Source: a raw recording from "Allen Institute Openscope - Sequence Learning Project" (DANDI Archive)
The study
Head-fixed mice on a running wheel passively watch three 2 s greyscale natural movie clips (A, B, C) while two-photon microscopy images four visual cortical areas at two depths each, before, during and after training on the sequence A-B-C. It asks whether cortical neurons come to predict a learned sequence.

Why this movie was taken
One recording of many, not chosen for its content. It is from the random-order period after 500 A-B-C repeats, 58 min into the first training session on record. Awake female mouse 688426, 145 days; Cux2-CreERT2;Camk2a-tTA;Ai93: GCaMP6f in upper-layer excitatory neurons, brighter when a cell fires. Area LM, 161 µm deep, single plane. Left: fluorescence, fixed contrast. Right: dF/F against each pixel's clip median, 0% black to +66% white; flickering speckle is noise. 142 frames, 0.42 s apart, each averaging 4 raw frames; motion-corrected, smoothed; 1.2 µm pixels. Onsets (s): B -1.2, grey 0.8, C 2.8, A 4.8, A 6.8, A 8.8, grey 10.8, C 12.8, grey 14.8, grey 16.8, A 18.8, grey 20.8, B 22.8, C 24.8, grey 26.8, C 28.8, A 30.8, B 32.8, B 34.8, grey 36.8, A 38.8, C 40.8, B 42.8, C 44.8, grey 46.8, 48.8, 50.8, A 52.9, B 54.9, B 56.9, grey 58.9. Running (cm/s, 3 s means): 24 3 0 0 23 43 14 0 7 26 4 3 10 45 13 0 0 0 3 38.

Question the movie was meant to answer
Which cells change in brightness, when, and is there any relation to the clips, grey screen or running?

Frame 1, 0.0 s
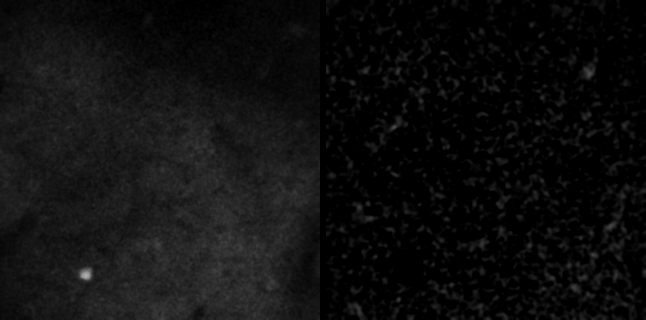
This is layer 2/3 of LM, a higher visual area that receives much of its input from V1. The labelled cells are excitatory pyramidal neurons, interconnected locally and sending output to other cortical areas. When one fires, calcium enters through voltage-gated channels, binds GCaMP6f and brightens the soma; the signal then decays over several hundred milliseconds as calcium is pumped out, so it reports bursts better than single spikes. In mouse visual cortex, responses depend on the image and also on running and arousal. Here A, B, C and grey arrive in random order after A-B-C training, so clip-driven firing can be compared with firing tied to locomotion or to an unexpected transition.

Right now the mouse is running and is 1.2 s into clip B, yet the population is largely quiet. Most somata barely stand out from the diffuse neuropil glow of dendrites and axons; the dark patches are probably vessels or their shadows. One compact soma is bright but absent from dF/F. Its fluorescence is about 15% below its own median, so it is resting rather than in a transient, and modest rises in it would not show in dF/F; it may be overfilled with indicator or chronically high in calcium. Only a small patch toward the upper right is faintly above its median, too weak to link to B or running.

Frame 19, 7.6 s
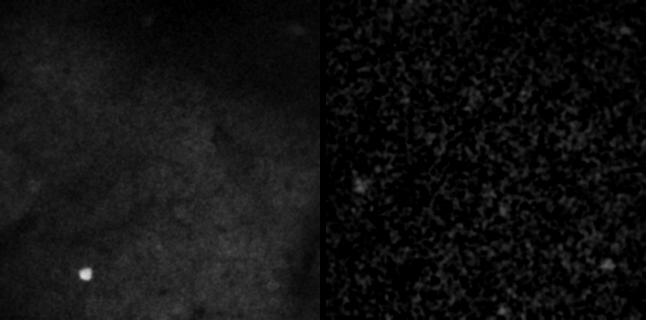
LM fires sparsely here: a few cells burst one at a time while the rest stay near baseline. As grey begins, a thin process, probably a dendrite or axon segment, brightens by 0.8 s, peaks at 1.3 s and has mostly faded by 2.5 s. The chronically bright soma also flares by about 15% at 0.8 s and shows a dendritic stub, a small event that its high median hides in dF/F. An upper-left cell fires at 1.7 s. A blurred cell in the far upper corner peaks near 2.5 s, late in grey. It remains weakly elevated through C and the first A, longer than a single GCaMP6f decay would predict, so a trickle of further spikes is likely.

The two strongest transients come during the first A. An upper-middle soma appears at 5.5 s and peaks at 5.9 s, 1.1 s into the clip; its ring shape reflects indicator in the cytoplasm but not the nucleus. A left-edge soma then fires hard at 6.7 s, 1.9 s into A. Both have largely faded by 7.6 s, 0.8 s into the repeated A, as expected after brief bursts. They fire with the mouse almost still, so running is not required. They may prefer different moments in A, which later A presentations can test. Meanwhile the bright soma creeps up again from about 5.9 s. Running slows from 24 to 0 cm/s without a visible population-wide drop.

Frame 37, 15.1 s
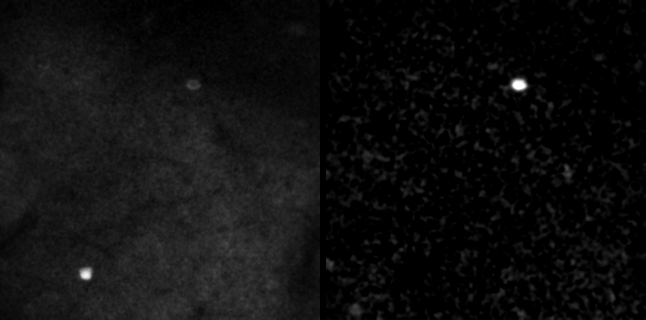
Different neurons fire late in the second A and in the third, with the mouse standing still. An upper-middle soma, not the one that fired in the first A, bursts at 8.4 s, 1.6 s into the second. The chronically bright soma, already creeping up, begins to fill its dendrites at 8.4 s and peaks at 9.7 s with calcium well into the arbor; it stays raised into grey. At 12.6 s its dF/F is only a faint filled disc, gone by 13.9 s, although the soma is still brighter than before the bout. The weaker rise in its centre and this slow fade suit indicator in the nucleus, where calcium changes lag; the overfilled reading gains support, but the cell still responds.

The left-edge soma that fired late in the first A bursts again 1.3 s into the third, making it the best A candidate so far, although it added no burst in the second. The far-corner cell rises again too, but it also peaked in grey.

A right-hand cell begins firing late in grey and peaks at 13.0 s, 0.2 s into C, so its onset precedes the clip. A ring-shaped soma fires just after C ends (15.1 s); it lies about 50 µm from the soma that fired in the first A, so it is a different cell. Running resumes at 12–15 s without a population-wide rise.

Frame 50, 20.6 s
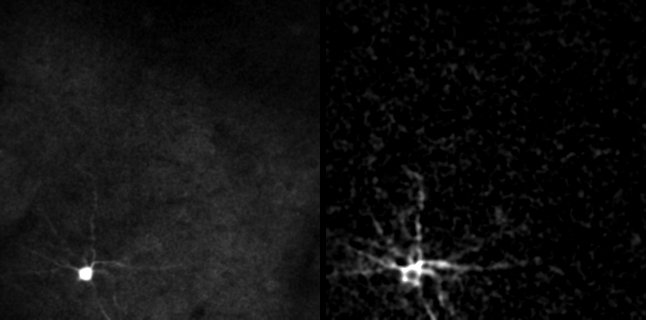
A fast run comes with sustained firing in one neuron while most of LM stays quiet, and the bright neuron bursts as the run slows. The ring-shaped soma that fired after C stays active from 15.1 to 18.1 s, across two greys and at 43 cm/s; it dips at 16.0 s and recovers, so it probably fires repeated bursts. Two weaker somata farther right are raised with it at 15.6–16.8 s. The screen is unchanging grey, so running or arousal is a better guess than an image. Another cell fires at 17.7–18.5 s, an upper-left soma bursts from 18.1 s, before A begins, and one more is bright at 18.9 s, too near A's onset to credit to A.

The chronically bright neuron then fires its strongest burst yet, late in A. Its soma and proximal dendrites begin to rise faintly at 19.8 s, and by 20.6 s, 1.8 s into the clip, calcium fills the arbor far from the soma. Backpropagating spikes opening dendritic calcium channels are the likely cause, though synaptic input could add to it. The dF/F rim around a darker centre again fits a lagging nuclear signal. Its previous bout also began late in an A, so it is now the best A candidate, although two bouts are few and that one continued into grey. The left-edge cell and the other earlier A responders show no clear signal now, which weakens them as A candidates.

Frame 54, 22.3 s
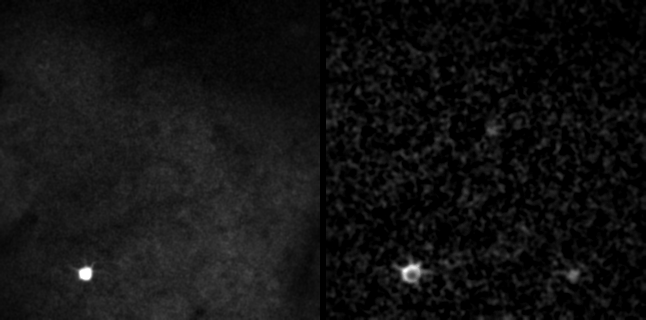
The large burst winds down as A gives way to grey, and calcium leaves the neuron from the outside in. Distal dendrites are already dimmer at 21.0 s and indistinguishable from noise by 21.5 s, while the soma and dendritic stubs stay raised. Thin dendrites have more membrane per volume, so pumps and exchangers probably clear them faster. The stubs brighten slightly again at 21.9 s, perhaps from a few extra spikes, so the somatic signal in grey need not be pure decay. The dark centre fills in as the rim weakens, further support for slow calcium equilibration in the nucleus.

This second fade after A offset resembles the first and keeps the cell the leading A candidate. However, running also stops about now, so clip and locomotion are not separated here.

Elsewhere a right-edge soma flickers weakly at 21.0 s, and two others rise faintly at 22.3 s, late in grey with the mouse still. They are too weak to call grey responses, and most of the population remains quiet.

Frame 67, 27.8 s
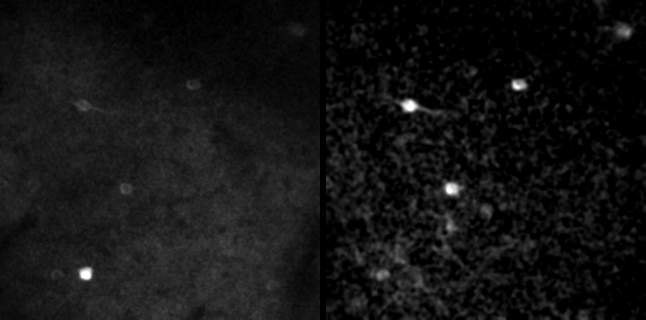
The brightest neuron bursts again around the change from grey to B: its dendrites lengthen slightly at 22.7 s, and by 23.1 s, about 0.3 s into B, calcium reaches the distal branches. It had not settled since the last burst, and the mouse is standing still, so neither A nor running is required. The cell may instead have a long bout of bursting with its own timing. Its thin dendrites fade by 24.0 s and a weaker burst refills them at 25.2 s, early in C. The soma then declines to a filled disc at 26.9 s and has lost most of its dF/F by 27.8 s, again as expected if nuclear calcium lags.

Activity passes to other cells. A soma near the lower edge stays raised from 25.2 to 26.9 s, and different somata fire briefly at 26.1 and 26.9 s. At 27.8 s, 1 s into grey, three strong somata, one with a process, are active, and the far-corner cell has been up since 26.9 s. The upper-middle soma of the three, faint from 27.3 s, is the ring-shaped cell that fired through the fast run at 15–18 s. Both times C had just given way to grey and the mouse was running, so C offset and running remain unseparated for this cell.

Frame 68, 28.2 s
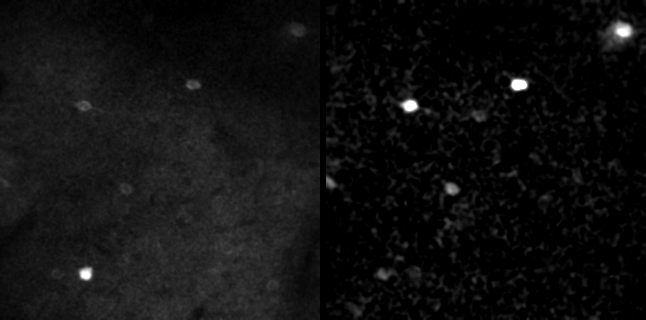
The group of cells active after C gave way to grey is now splitting up, each neuron following its own time course rather than rising and falling together. The upper-middle soma and the far-corner cell climb further, so they probably kept spiking through the last 0.4 s. The central soma has already lost much of its signal, as after a brief burst that has ended. The neuron with the process keeps a bright soma while its process fades almost to noise, again consistent with faster calcium clearance in thin neurites. A soma at the left edge begins to rise.

The upper-middle soma has now fired in two runs and was silent while the mouse stood still between them, so running is a reasonable guess for it. The far-corner cell is less clear: it also peaked late in the first grey, with running, but it rose during the third A with the mouse still, and the fast run at 15–18 s did not recruit it, so neither grey nor running explains its firing alone. The chronically bright neuron keeps fading, without a new burst.

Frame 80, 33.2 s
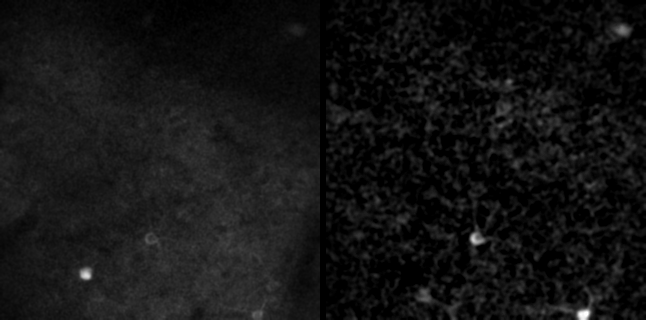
LM falls nearly silent through A, then two neurons fire as B begins. The cells active in grey wind down at different rates: the process-bearing neuron fades to near baseline by 29.4 s, while the upper-middle one dims at 29.0 s, fires again at 29.4 s, 0.6 s into C, and fades by 31 s as running slows. Its firing continued from grey into C, so C did not start it. The far-corner cell declines over about 5 s, too slow for GCaMP6f decay alone, so it probably keeps spiking at a falling rate. A soma toward the lower left bursts at 29.4–29.9 s.

No strong somatic burst appears during A, and the chronically bright neuron keeps dimming without a new one, further weakening its A preference. Running has dropped to 4 cm/s, so low arousal could contribute.

By 33.2 s, 0.4 s into B, a lower-middle neuron shows a bright cytoplasmic rim and thin processes, and a lower-edge neuron fills its soma and proximal dendrites. The lower-edge neuron is the one that fired in C at 25–27 s, so it is not specific to B. C-A-B happens to follow the trained order, so B may have been predictable here; the repeated B at 34.8 s can test whether image or transition matters.

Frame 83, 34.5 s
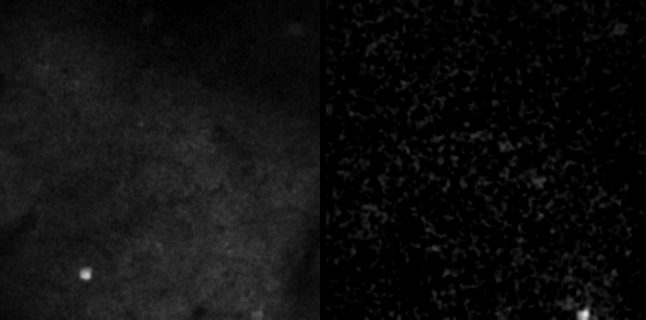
The two neurons that fired at B onset part ways: one gives a brief burst, while the other stays active through most of the clip. The lower-middle neuron loses its cytoplasmic rim and processes within about 0.4 s, by 33.7 s, as expected if it fired a few spikes that GCaMP6f reported and then stopped. The lower-edge neuron remains bright to 34.5 s; it dips at 33.7 s, then its soma and process strengthen again at 34.1 s, so it probably fired a second burst 1.3 s into B. Its process then fades before the soma, matching the faster clearance seen in other cells. An upper-middle soma is raised only at 33.7 s.

The neuropil was also diffusely brighter at 33.2 s and dims over B, which could be a brief onset-driven input, though a small axial shift could do the same. The far-corner cell finally nears baseline. The mouse is nearly still, so fast running is not needed. The repeated B, due at 34.8 s, will test the lower-edge neuron.

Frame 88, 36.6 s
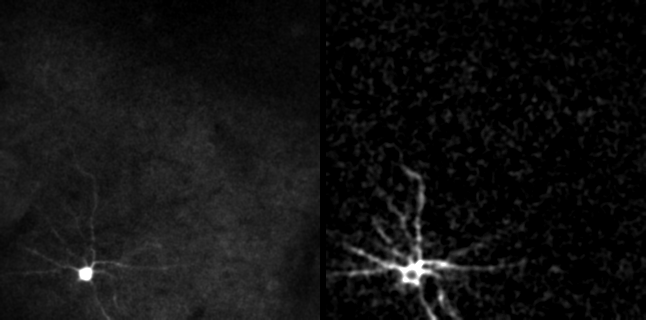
The chronically bright neuron starts a new bout in the repeated B, filling its arbor with calcium late in the clip. Its soma creeps up from 35.3 s, too little to show in dF/F, then the cytoplasmic rim and proximal dendrites rise at 36.2 s, and by 36.6 s, 1.8 s into B, distal branches are bright too, probably because repeated backpropagating spikes are opening dendritic calcium channels. The dF/F centre stays dark, as expected if nuclear calcium lags. Bursts in both A and B argue further against A preference; strong bouts begin 11–16 s apart, so slow intrinsic or network timing is possible, and running is only starting to pick up.

The repeated B fails to re-drive either earlier B-onset neuron: the lower-edge cell fades to baseline by 35.8 s and the lower-middle one stays quiet. That weakens simple image drive, though adaptation or dependence on the A-to-B transition remains possible. Instead, another upper-middle soma, not the run-related one, flares with its process at 34.9 s, probably too soon after B onset to credit to that image; the process fades first and the soma is near baseline by 36.2 s.

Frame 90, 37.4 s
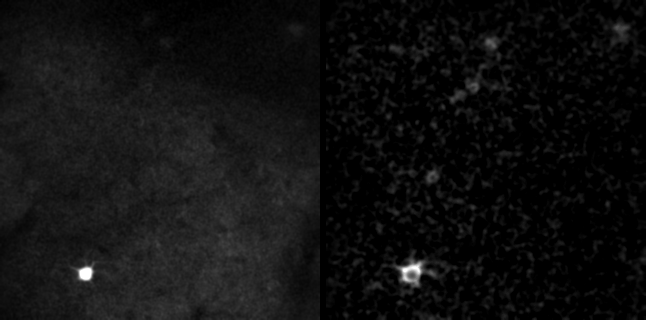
The chronically bright neuron's burst subsides as B gives way to grey, and its dendrites clear far faster than its soma. Distal branches, filled at 36.6 s, are mostly lost in noise by 37.0 s, and by 37.4 s only the cytoplasmic rim and dendritic stubs stay bright. This again fits quicker calcium extrusion in thin neurites. The centre, still dimmer than the rim, stays raised as the rim weakens, as expected if nuclear calcium lags.

By 37.4 s, 0.6 s into grey, the far-corner cell is up again. An upper-middle soma is also weakly raised, with two spots in a line below it that are probably parts of its own process, and a faint ring-shaped soma appears above the bright neuron. The far-corner cell has now risen in three grey periods that overlapped some running, but grey with fast running at 15–18 s did not clearly recruit it. Clip offset plus rising locomotion is therefore only a guess; the next frames should show whether these cells keep climbing.

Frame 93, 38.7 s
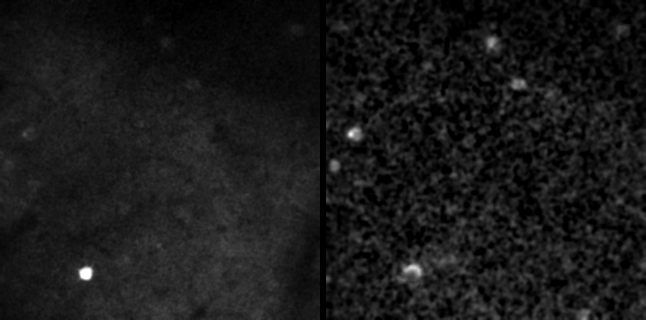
LM's grey-period activity spreads to other neurons as the mouse begins to run, without becoming synchronous. By 37.9 s an upper-middle soma near the top has burst and a thin process below it, probably its own, has filled; the process is nearly lost by 38.3 s while the soma fades gradually through 38.7 s.

The chronically bright neuron holds its rim and dendritic stubs through 37.9 s, suggesting a few further spikes, then loses most of its stubs by 38.3 s and dims to a partial rim.

The far-corner cell stops climbing and weakens, so clip offset plus running looks less convincing as its drive. A left-edge soma appears at 38.3 s. By 38.7 s another on the left joins, and so does the ring-shaped upper-middle soma that fired in both earlier strong runs, still too early to credit to A at 38.8 s. The neuropil brightens by about 6% at 38.7 s, its largest rise so far. Arousal as running builds is a likely cause; the cells keep their places and outlines, though a small axial shift cannot be excluded.

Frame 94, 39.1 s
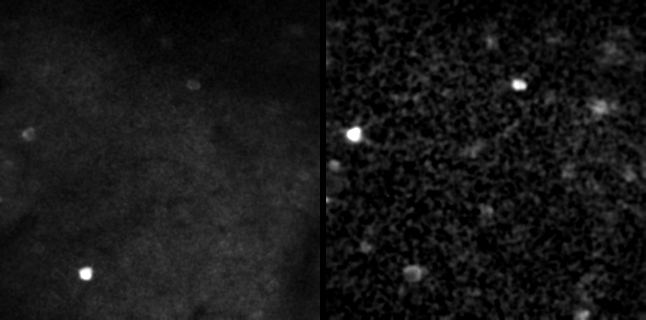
Firing sharpens in two neurons as A begins and the mouse speeds up. The soma on the left and the ring-shaped upper-middle one both climb steeply by 39.1 s, 0.3 s into A. GCaMP6f normally peaks well within one frame interval after a brief burst, so both probably kept spiking. The delay is long enough for visual input to reach LM, but both were already raised at 38.7 s. If that frame did not straddle A onset, their firing began in grey and A can at most have boosted it. The upper-middle soma has now fired in three runs under different stimuli, so running or arousal explains it better than A. The left-hand soma has no such history, and for it image and locomotion overlap.

A blurred upper-right cell strengthens and a soma right of centre appears faintly; both were weakly raised in the fast run at 15–18 s, which also points to running. The near-top soma fades, as after a brief burst. The chronically bright neuron's rim dims toward a filled disc, its usual end-of-bout pattern, with no new burst to A. A lower-edge soma strengthens, and several faint patches elsewhere could be weak recruitment or an axial shift. The neuropil stays raised but does not brighten further.

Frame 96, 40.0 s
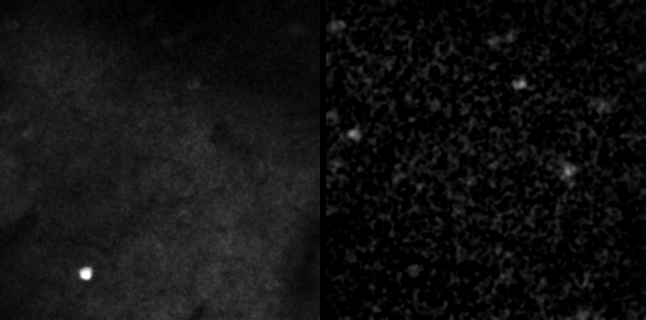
LM quiets again during A, even as running reaches its fastest stretch (45 cm/s on average), so strong locomotion recruits only a few cells in this plane. The two neurons that fired around A onset have largely faded. The left cell loses most of its signal by 39.5 s, leaving a cytoplasmic rim, and only a weak patch remains at 40.0 s; the upper-middle soma fades in parallel. Calcium extrusion after a short burst explains both, and neither shows sustained drive from the clip.

The chronically bright neuron completes its bout, its dF/F disc nearly gone by 40.0 s, 1.2 s into A, with no new burst. The lower-edge soma and the blurred upper-right cell also weaken. The neuropil settles to within 2% of baseline, so its rise was a brief event around the start of fast running rather than a response that lasts as long as the run.

One soma right of centre goes the other way: faint at 39.1 s, it strengthens at 39.5 s and persists. It was also weakly raised during the fast run at 15–18 s, when the screen was grey, so running is a better guess than A, although the signal is weak.

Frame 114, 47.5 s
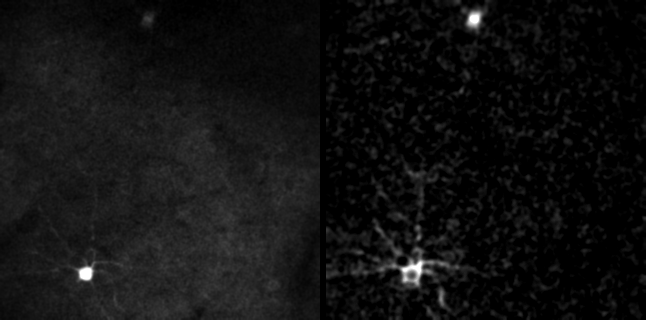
The chronically bright neuron begins another strong bout, filling its arbor with calcium by 47.5 s, 0.7 s into grey with the mouse still. Its dF/F rim around a darker nucleus again fits lagging nuclear calcium. A smaller event came first: its soma rises from 44.2 s, late in B, shows a clear rim at 45.0–45.9 s and is weak by 46.3 s. The strong rise is absent at 47.1 s, so it starts in early grey and no clip shares its bursts; strong bouts recur roughly 11–16 s apart, and slow intrinsic or network timing remains a guess. A blurred top-edge soma is faint at 45.0 s and strong from 46.7 s, ahead of this neuron, so shared input is possible but not shown.

Before this, LM fires sparsely. The ring-shaped upper-middle soma fires again at 40.4 s, late in A with the mouse still running, and is nearly silent by 42.1 s as running slows. The soma right of centre persists into C and fades over the same period, so A is not its sole drive. An upper-left soma is raised early and late in that C but silent in the next, so the image alone does not explain it. A right-hand soma bursts at 42.9 s, 0.1 s into B, but it was already rising at 42.5 s; it behaved alike around C onset at 13 s. Two other structures brighten during B, before near-silence late in C.

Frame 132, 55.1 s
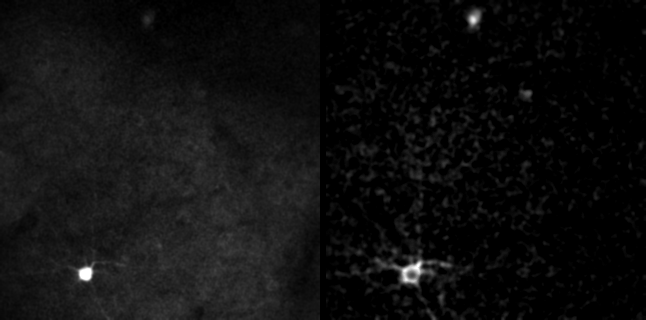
The chronically bright neuron keeps firing into a 6 s grey period, then bursts again late in A. Its distal dendrites have cleared by 48.8 s, while the rim brightens again at 49.2 and 50.5 s, so further spikes prolong the bout. The soma passes toward a filled disc after 51.3 s and is lost from dF/F by 52.6 s, again fitting fast dendritic extrusion and lagging nuclear calcium. It is silent until 54.3 s; then its rim and dendrites rise at 54.7 s, 1.8 s into A, and strengthen at 55.1 s, early in B. Late A recurs among its bursts, but other As failed to drive it. This bout comes about 7 s after the last, which weakens the 11–16 s timing idea.

The top-edge soma peaks at 48.0 s and again at 49.2–49.6 s, roughly trebling its resting fluorescence, then declines from 50.1 s and recovers a little at 54.3–54.7 s. These rises fall close to the bright neuron's, so shared input is a fair guess, although that neuron's earlier bouts passed without it. Its several seconds of signal imply continued spiking. Other somata fire briefly: a lower one (48.0–48.8 s) and an upper-left one (49.6–50.1 s) in grey, then two toward the upper right in A, one at 53.4 s and its neighbour at 53.9 s. The mouse is still for most of this, so neither running nor a changing image is needed.

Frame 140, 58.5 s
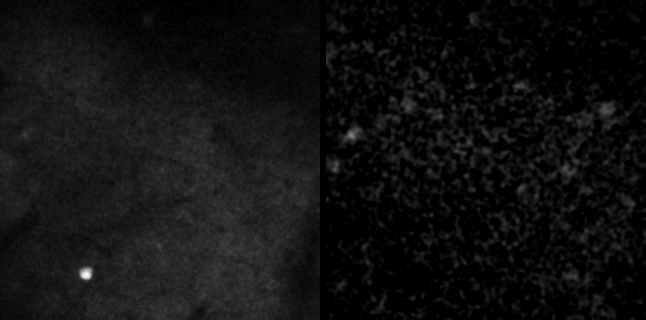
The chronically bright neuron ends a short bout, and LM falls nearly silent before weak activity returns with running. Its distal dendrites are lost in noise by 55.5 s, its dF/F rim becomes a filled disc by 56.4–56.8 s, and little is left by 57.2 s, the same fast dendritic, slow nuclear clearance as before. It stays quiet to 58.5 s, 1.6 s into the repeated B, although it burst by that point in the earlier repeated B, so that sequence does not reliably drive it.

A-to-B recurred here, yet neither earlier B-onset neuron clearly responds at 55.1 or 55.5 s. That weakens the transition explanation, though the preceding clip differed (grey, not C). The top-edge soma fades gradually, and two compact structures flare singly at 56.8 and 57.2 s.

At 58.5 s fast running has resumed (38 cm/s average), and five cells that rose near 39 s, in the previous fast run, rise weakly together: the left-hand soma, the left-edge one, the ring-shaped upper-middle one, the blurred upper-right one and the soma right of centre. The stimulus was A then and is B now, so running or arousal is the shared factor. The neuropil also brightens slightly. An axial shift with running could bring the same cells up, so the weakest of them remain doubtful.

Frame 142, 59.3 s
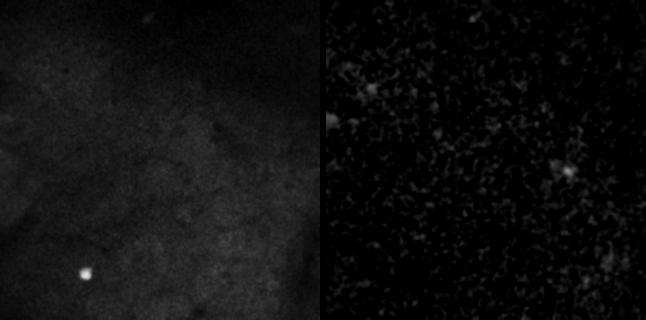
LM's weak running-related activity passes from cell to cell as B ends and grey begins, and the broader rise at 58.5 s does not last. The left-hand soma is already fading at 58.9 s, when a soma at the left edge shows a brief cytoplasmic rim that is lost by 59.3 s. Only a soma right of centre can be followed throughout: faint at 58.5 and 58.9 s, it is clearly brighter 0.4 s into grey. It probably fired more spikes, but its rise began in B, so grey is not its trigger; it has now been raised in all three of the fastest runs.

The neuropil dims at 59.3 s while two different patches appear on the left. Separate brief firing is possible, but with the mouse running, an axial shift could swap cells in and out of focus. As near 39 s, the neuropil rise is brief rather than lasting as long as the run. The chronically bright neuron shows no new burst.

Over this minute, LM fired sparsely and mostly asynchronously, with no cell reliably tied to a clip or to grey. A few cells, above all the ring-shaped upper-middle soma, did follow running; so few repeats cannot rule out learned prediction.

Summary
In layer 2/3 of LM, visual input and running-related signals act on pyramidal neurons whose recurrent excitation is held down by inhibition, so few fire at once. GCaMP6f reports the calcium that enters as they spike. Over this minute, small, changing sets of cells fired while most stayed near baseline (0.0 s). One neuron, bright even at rest, dominated. It burst from about 8.4, 19.8, 22.7, 36.2, 47.5 and 54.7 s, with calcium spreading into its dendrites, and distally in most bouts (36.6 s). Dendrites cleared within about a second; the soma passed from a rim to a filled disc over a few seconds (22.3, 40.0 s), and its last fluorescence drained over several more. Other cells fired in loose groups: singly in the three As (5.9–10.1 s), after C gave way to grey (27.8 s), at B onset (33.2 s) and around A onset as running began (38.7–39.1 s). Each then followed its own time course. Fast running brought no broad somatic recruitment, but it did bring back some of the same few cells.

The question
Partly: the movie shows which cells change and when, and running is the best match. A ring-shaped upper-middle soma fired strongly in three runs (15.1–18.1, 27.3–30.7, 38.7–41 s), weakly in two others, and hardly at all at rest (correlation with speed about 0.6). In the same field the next day it was again active mainly in a fast run, though hardly in a second one. Its outline is visible in the same place at rest, so a focus shift is an unlikely cause. A soma right of centre was weakly raised in all three of the fastest runs (15–18, 39–42, 58–59 s) but not the next day, so it is less secure. At 58.5 s five cells from the 39 s run rose weakly together, under B rather than A. In other work, LM layer 2/3 contains neurons that rise and others that fall with running (PMC8967903). No clip or grey preference exceeds chance: the bright neuron burst in A, B and around grey, and failed to burst in other presentations (20.6, 23.1, 36.6, 47.5 s). A left-edge cell fired in the first and third A but not later. Neither B-onset neuron answered the later Bs, and one of them had already fired in C. Learned prediction cannot be tested with so few repeats.

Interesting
First, the bright neuron appears to hold indicator in its nucleus, since its dF/F centre outlasts its rim as bouts fade (22.3, 40.0 s). It was equally prominent the next day. In other work, nucleus-filled GCaMP neurons respond less to sensory stimuli (PMC9699699), so its bursting may be abnormal. I am fairly confident about the lag and unsure about ill health. Nuclear staining afterwards, or following the cell across sessions, would test this.

Second, that neuron's bouts all began during slow running or rest, and its fluorescence fell with running speed both here and the next day (correlations about -0.4 and -0.5). It may be suppressed by locomotion, perhaps through inhibition. Confidence is low to moderate: runs are few, and one burst the next day began while the mouse was running. The full session, with pupil size, would test it.

Third, the far-corner cell (27.8–34.5 s) and top-edge soma (46.7–57 s) stayed raised for seconds, longer than GCaMP6f decay. Continued spiking is likely, and the top-edge soma rose close to the bright neuron's bursts from 47.5 s on, so they may share input. Blur makes out-of-focus signal possible. Spike inference from raw frames and imaging neighbouring depths would help.

